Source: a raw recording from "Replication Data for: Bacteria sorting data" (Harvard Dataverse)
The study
Group A Streptococcus are carried by flow through a deterministic lateral displacement (DLD) device, a microfluidic pillar array that sorts particles by effective size. The deposit holds the videos and images of bacteria in the device (device 1 of the paper) and in batch.

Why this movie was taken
It is one of several short clips following passages along pillar rows; others show two outlets and an outlet reservoir. The authors cropped it to about two pillar rows, inferred to lie in the section with the first critical diameter. Flow runs left to right. Large fixed circles are pillars, not cells; small moving objects are inferred to be bacteria or clusters. The species is non-motile, so movement is passive; whether the cells were alive is not recorded. Top: transmitted light (probably brightfield), grey. Bottom: the same frames, lightly smoothed, with static background and pillar vibration subtracted; mid-grey means no change, dark and bright are optical contrast, faint pillar outlines are artefacts. 231 frames, 40X per the file name, JPEG-compressed, enlarged 2x. Strain, flow rate, pixel size and frame interval are unknown. No stimulus is recorded.

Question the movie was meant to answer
When an object is carried through this section, what path does it take relative to the pillar rows, and does its shape or orientation change on the way?

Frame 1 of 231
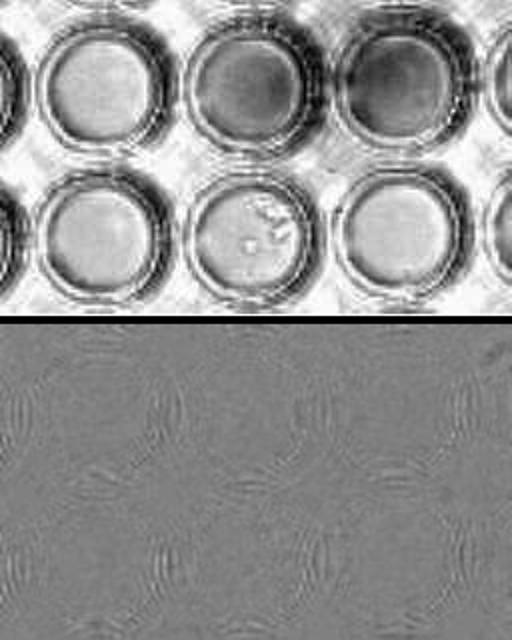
Group A Streptococcus is a non-motile coccus, roughly a micrometre across in other work. It divides in successive parallel planes, and daughters stay joined until hydrolases cut the shared wall, so it travels as single cells, pairs, chains or clumps. Here the fluid must do all the moving. In a DLD array, each pillar row is usually slightly offset from the last. A particle small enough to stay in the streamline next to a pillar slips between rows (zigzag), while a larger one is pushed out of that streamline and keeps to its lane (bump). A chain has no single size: it may act like its width when aligned with the flow and like something larger when it tumbles. The movie therefore asks whether a bacterial object's path and posture change together.

For now the lanes between these pillars hold almost no distinguishable bacteria. The background-subtracted view is nearly flat, apart from a small, dark, oblique smear in the lane at the downstream edge, above the last pillar of the upper row. It is possibly a chain or cluster about to leave, but one frame cannot show its motion. The bright specks over one lower-row pillar vanish on subtraction, so they are fixed, perhaps adhered material, and not in transit.

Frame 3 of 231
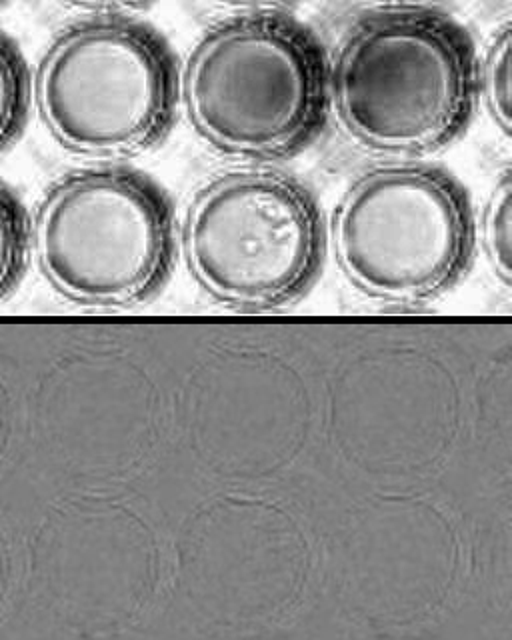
The object at the downstream edge now looks like passing cargo, probably a streptococcal chain or small clump: over two frames its dark smear shifts downstream to the edge of the field and is now almost out of view. Movement in the flow direction is what a non-motile coccus carried by the fluid should show, and it makes a fixed deposit unlikely. It advances by only a small fraction of the pillar spacing per frame, so a later object crossing the whole field should be sampled many times if it travels similarly. This one leaves too soon to reveal zigzag or bump motion, and its slant cannot be separated from clipping at the edge.

No other bacterial object stands out in the lanes, although a very faint spot beside the upstream shoulder of the first full upper-row pillar could be an out-of-focus cell. The specks over the lower-row pillar stay put, as expected for adhered material. The sharper pillar outlines reflect residual vibration, not cells gathering on the pillars.

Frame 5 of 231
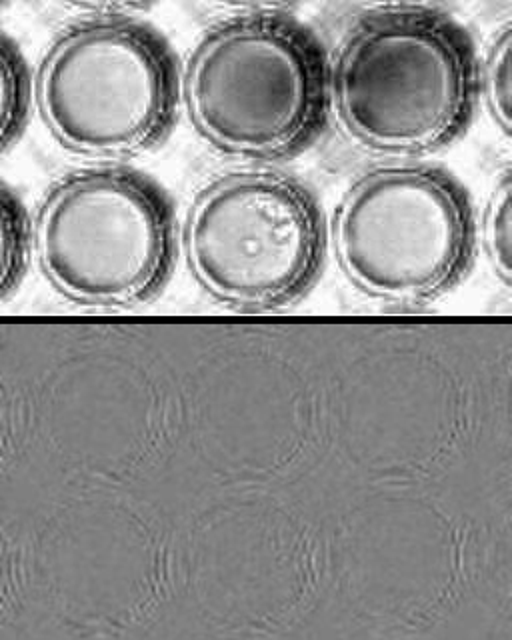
No dark bacterial object can be made out in the lanes now. The probable chain or clump at the downstream edge has gone, and nothing remains where it passed, which fits cargo carried away by the fluid better than cells sticking to a pillar. The cocci cannot swim back, so this passage is over, with its route through the rows still unknown.

The lanes are not truly empty. The very faint spot over the first full upper-row pillar has moved downstream along the pillar's upstream shoulder toward its crest, as a carried object should, so it is probably an out-of-focus cell or small chain, too faint to give a length or posture. Detectable cargo therefore underestimates what the fluid carries, since a lone coccus or a pair at the wrong depth has too little contrast to stand out in one frame. The paired fringes along the pillar sides come from residual vibration, not from cells squeezing through the gaps.

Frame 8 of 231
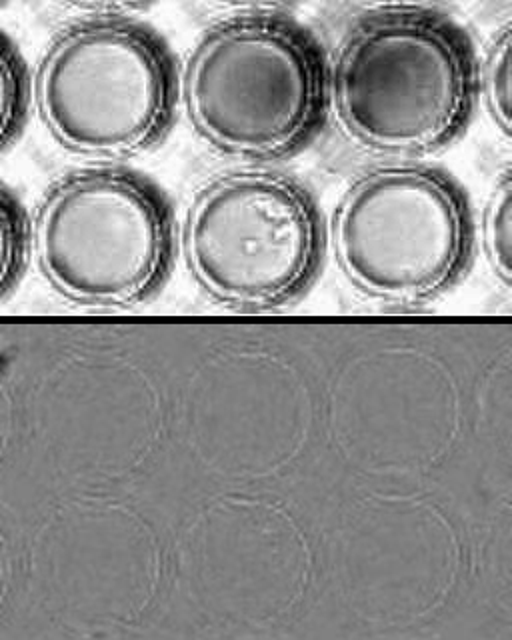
A second bacterial object, probably another streptococcal chain or clump, is now being carried into the field. Its leading part emerges at the upstream edge, beside the shoulder of the cut-off pillar in the upper row. It is barely detectable at first and then darkens as more of it comes into view, as expected for passive cargo moving with the flow. Its outline looks slanted, but most of the object may still be outside the field, so neither length nor orientation can be read yet.

This arrival is more useful than the last, because nearly the whole field lies ahead of it. At the first full pillar, it will either stay in the lane above the upper row or slip down between pillars, and its effective size should bias that choice.

A much fainter smudge in the lane between the two rows, near the downstream edge, may be an out-of-focus cell or small chain, but it barely exceeds background.

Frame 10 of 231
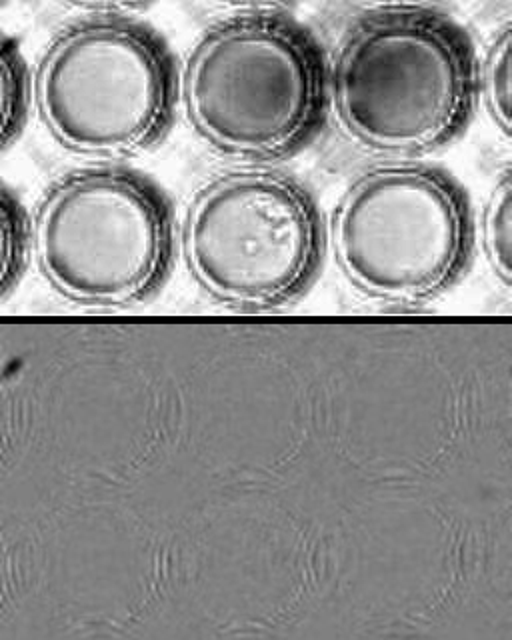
The fluid has carried the second bacterial object far enough for nearly all of it to be seen: a compact, elongated body about twice as long as wide, roughly a fifth of a pillar's diameter. That shape fits a pair, a short streptococcal chain or a small clump, though individual cocci are not resolved, so the cell number is unknown.

It is passing the downstream shoulder of the cut-off pillar, and its leading end moves downstream and slightly down, toward the mouth of the gap before the first full pillar. That may be flow curving round the pillar rather than the start of a zigzag. Its leading end is tilted up, so its long axis lies across the pillar's curved side instead of along it. This posture could make it act larger than its width. The tilt barely changes here, giving no clear sign of tumbling.

The faint smudge between the rows persists and seems to creep downstream, which makes a real out-of-focus cell or chain more plausible.

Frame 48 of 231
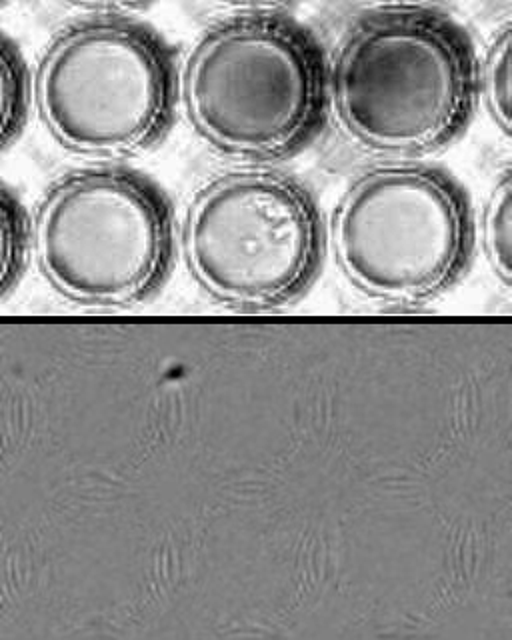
The fluid has turned the second bacterial object end over end while carrying it past the first full pillar, without letting it drop between rows. Its raised leading end sinks as it climbs, until by frames 28–32 it lies roughly along the flow at the crest. Just past the crest, by frames 35–37, it stands across the flow as a faint beaded line up to about twice its earlier length. It then tilts back and darkens, leading end raised again, by frame 48. That is about half a turn in the sense expected beside a wall below it, where fluid farther out moves faster. A tumbling chain explains the order well, although focus could alter its apparent length.

It occupies nearly the same place relative to the pillars as before, so the earlier downward drift was flow curving round a pillar, not the start of a zigzag. One pillar passed, at about 34 frames per pillar, cannot establish bump motion. It slows to half its average pace or less in each wider gap.

The smudge between rows has left downstream. The faint object ahead in the upper lane is carried on over the middle pillar, and another faint one enters behind.

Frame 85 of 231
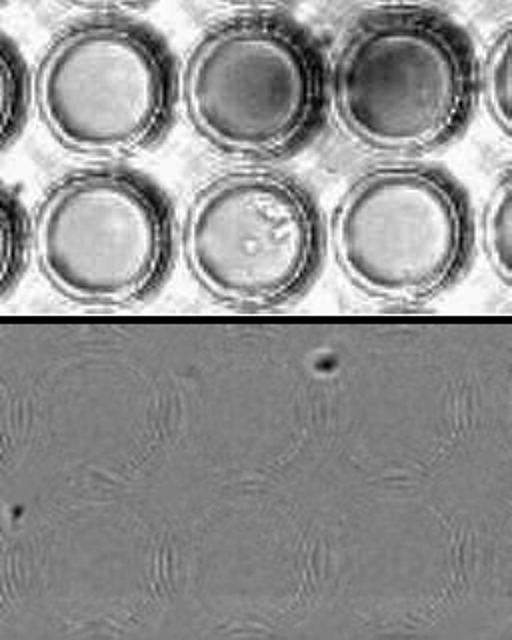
The fluid has carried the second bacterial object past another upper-row pillar and turned it through about another half turn, again without letting it drop between rows. It reaches the gap mouth after about 36 frames, only about a twentieth of a pillar diameter farther from the row than before, and again slows to about half its pace there. Two repeats strengthen the case for bump motion, but a rare zigzag step remains possible.

The turn has the same sense as the first. Near the shoulder the object lies along the flow; its trailing end lifts as it climbs (frames 64–71), it is steep at the crest, and beyond it leans downstream as a faint two-lobed line (76–79). The upper lobe then fades, leaving a compact dark body. Recurrence at the same place and in the sense wall shear would impose makes tumbling of a chain or loose clump more likely than a focus change alone, though part of it probably leaves focus. Nothing visibly breaks away.

The faint third object is real: it follows about one pillar behind in the same lane, while the faint one ahead leaves downstream near frame 77. A smaller, dark fourth, perhaps a pair or short chain, enters between the rows.

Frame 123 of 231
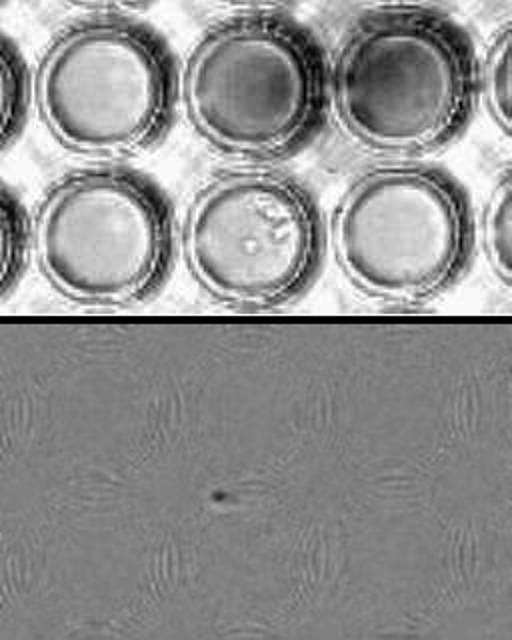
The flow has carried the second bacterial object past the last full upper-row pillar and out of the field by frame 112, without letting it cross the row. It tumbles about another half turn, becoming a faint, oblique beaded line beyond the crest (frames 98–100) before looking compact and dark. It clears this pillar in about 20 frames, against 34–36 for the previous two, and lies about a tenth of a pillar diameter farther from the row than at first. It has probably moved into faster fluid away from the pillars, though a change in depth could add to this. The third follows in the same lane into the gap before the last full pillar, then loses contrast around frame 118.

The fourth object, probably a pair or short chain, passes one lower-row pillar in about 27 frames without dropping between pillars, so it is not zigzagging at every pillar. Beyond the crest it turns from steep (about 70° to the flow at frame 107) to about 20° by frame 117, while staying dark and elongated, which favours real rotation. It then climbs the shoulder of the speck-bearing pillar, close to its wall, and speeds up as the lane narrows, while its leading end fades.

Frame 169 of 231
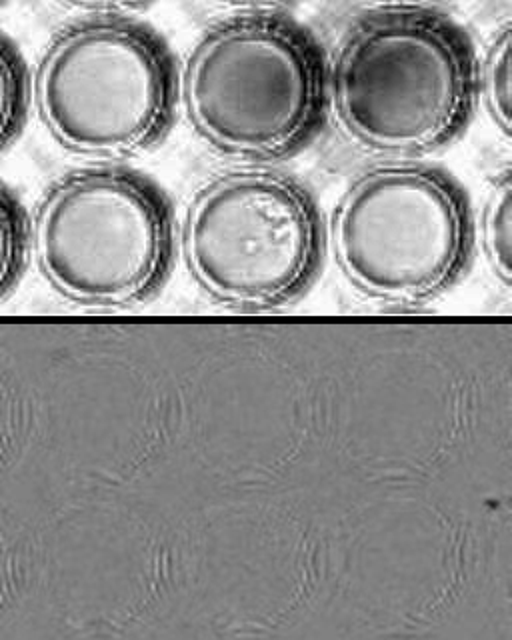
The flow has carried the fourth bacterial object past the speck-bearing pillar and the next one without dropping it into the lane below. After dipping behind the last full pillar's downstream shoulder, it is rising again toward the cut-off pillar. With the earlier passage, that makes three lower-row pillars cleared, strengthening the case for bump motion; a rarer zigzag step remains possible. The two pillars take about 21 and 28 frames, and it slows to less than half its average in the widening.

Its posture keeps changing with position. Over the speck-bearing pillar its faint end swings from ahead (frames 118–123) to below (132–136), a turn in the sense pillar-side shear would drive, and it then looks too round to read. Past the next pillar it stands upright (156–157), leans with its leading end raised, then that end fades and the body looks shorter and closer to the flow direction. Turning of a pair or short chain fits best, with focus adding to the fading.

The faint third object reappears beyond the last full upper-row pillar from about frame 128 and leaves by frame 142, still above its row. A faint fifth enters the upper lane at about frame 160 and is climbing the first full pillar.

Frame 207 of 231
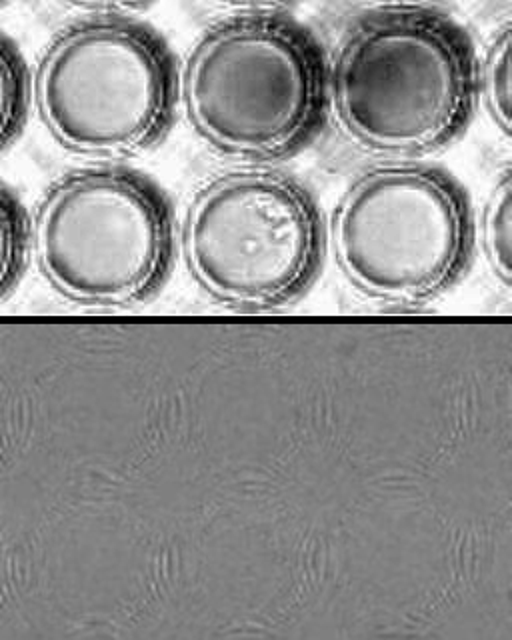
The flow is carrying a faint bacterial object up toward the crest of the last full pillar in the upper row, still in the lane above that row. It is very probably the fifth object, which has gone nearly two pillars downstream in 38 frames and again lies beside an upstream shoulder at much the same height relative to the row. It has therefore not dropped between pillars, which is compatible with bump motion but leaves a rarer zigzag step possible.

That implies about 20 frames per pillar, close to the second object's pace over its last pillar and faster than its first two. It also rides higher above the row than the second did when slow, so its position in the lane may explain the difference, as may its depth. It moves more slowly than its average through the wider gap mouth.

It almost vanishes near the crest of the middle pillar, around frames 194–198, then darkens again from about frame 200. A change in depth or posture could each do this, but the blurred outline gives no reliable length, cell number or tilt.

The fourth object has been carried out downstream between the rows, by about frame 174.

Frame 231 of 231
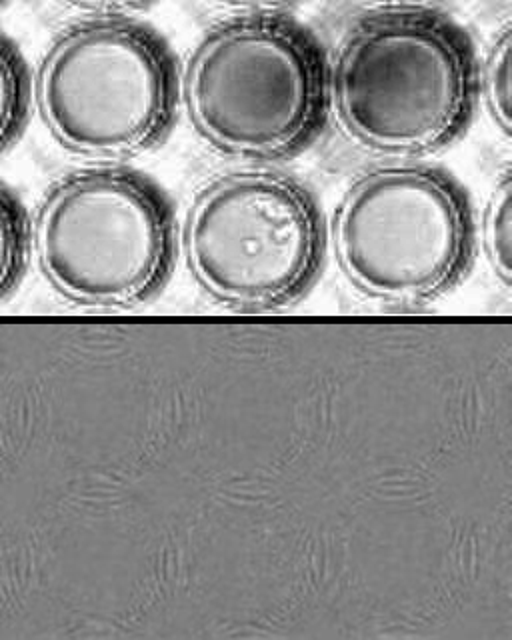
The fluid has carried the probable fifth bacterial object over the last full upper-row pillar and out of the field by about frame 227, without dropping it between rows. It takes about 18 frames from gap to gap, slowing in the wider gap, where it lies slightly farther from the row than before. It darkens before leaving and at frame 223 looks slightly elongated roughly along the flow, but blur and the field edge prevent a firm reading of tilt or cell number.

A faint sixth object enters between the rows at about frame 210, dips in the first gap, rises along the shoulder of the first full lower-row pillar and has just passed its crest at the end. It follows nearly the route the fourth took, slightly faster, and is too faint for its posture to be read.

None of the objects followed is seen to cross a row, even though each of those in the upper lane could be traced to the downstream edge. That favours bump-like paths, but a few pillars cannot exclude rarer zigzag steps. The half turns beside successive pillars, clearest in the second object, fit chains tumbling in shear.

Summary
Group A Streptococcus cannot swim, so flow carries its cells, chains or clumps past the pillars. In other DLD work, objects below a critical effective size periodically slip between rows (zigzag), while larger ones are displaced into a lane (bump) [PMC8951003]. Non-spherical cells complicate this, because orientation and tumbling change effective size [PMC5052630].

One probable chain or clump leaves in the first frames. In the upper lane, a very faint object is already present and leaves near frame 77. The dark second object enters at about frame 7, clears three pillars and leaves by frame 112. A faint third enters near frame 45 and leaves by 142, and a faint fifth crosses from about 160 to 227. Between the rows, a faint smudge leaves by frame 16, the small dark fourth object crosses from 81 to about 174, and a faint sixth enters near 210. None was seen to cross a row.

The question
Path: objects rise over each pillar, slow and dip beyond it, and return to a similar or slightly greater distance from the row (second, frames 10–110; fourth, 86–171; fifth, 160–226). The rows themselves rise about 1° downstream in this view, roughly one fiftieth of a pillar spacing per pillar, and the objects stay above them. This favours bump-like travel. Three pillars cannot exclude rarer zigzag steps, and the authors labelled this clip "displaced", so it was selected for such paths.

Orientation: it changes. The second object makes about half a turn at each of three pillars: along the flow near the crest, upright or steep just past it, then tilted back (frames 28–48, 60–84, 90–103). The fourth turns in the same sense past its first pillars (frames 107–136). The sense is that expected from shear beside a pillar. Fading lobes may be focus. Intrinsic shape change is not shown.

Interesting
1. Pace varies within one object as well as between objects. The second takes 34, 36 and then 20 frames per pillar, ending about a tenth of a pillar diameter farther from the row. The fifth, which rides higher in the lane, takes 18–20, and the fourth 21–28. Distance from the pillars probably sets much of this, with depth as the alternative. Three-dimensional tracking with tracer beads would separate them.

2. About half a turn per pillar in the second object suggests that the array's repeated shear sets the tumbling rhythm, so effective size would vary at fixed places along the route. Confidence is moderate: it rests on one well-resolved object. Fluorescent chains of known length at several depths would test whether the rhythm depends on length.

3. No followed object visibly stuck or broke apart, even when the fourth passed close to the speck-bearing pillar, whose specks stayed fixed. Weak adhesion and robust septal links could explain this, but the sample is tiny and the specks may not be bacterial. Viability staining and coated pillars over longer runs would test adhesion; chain-length counts before and after passage would test breakage.

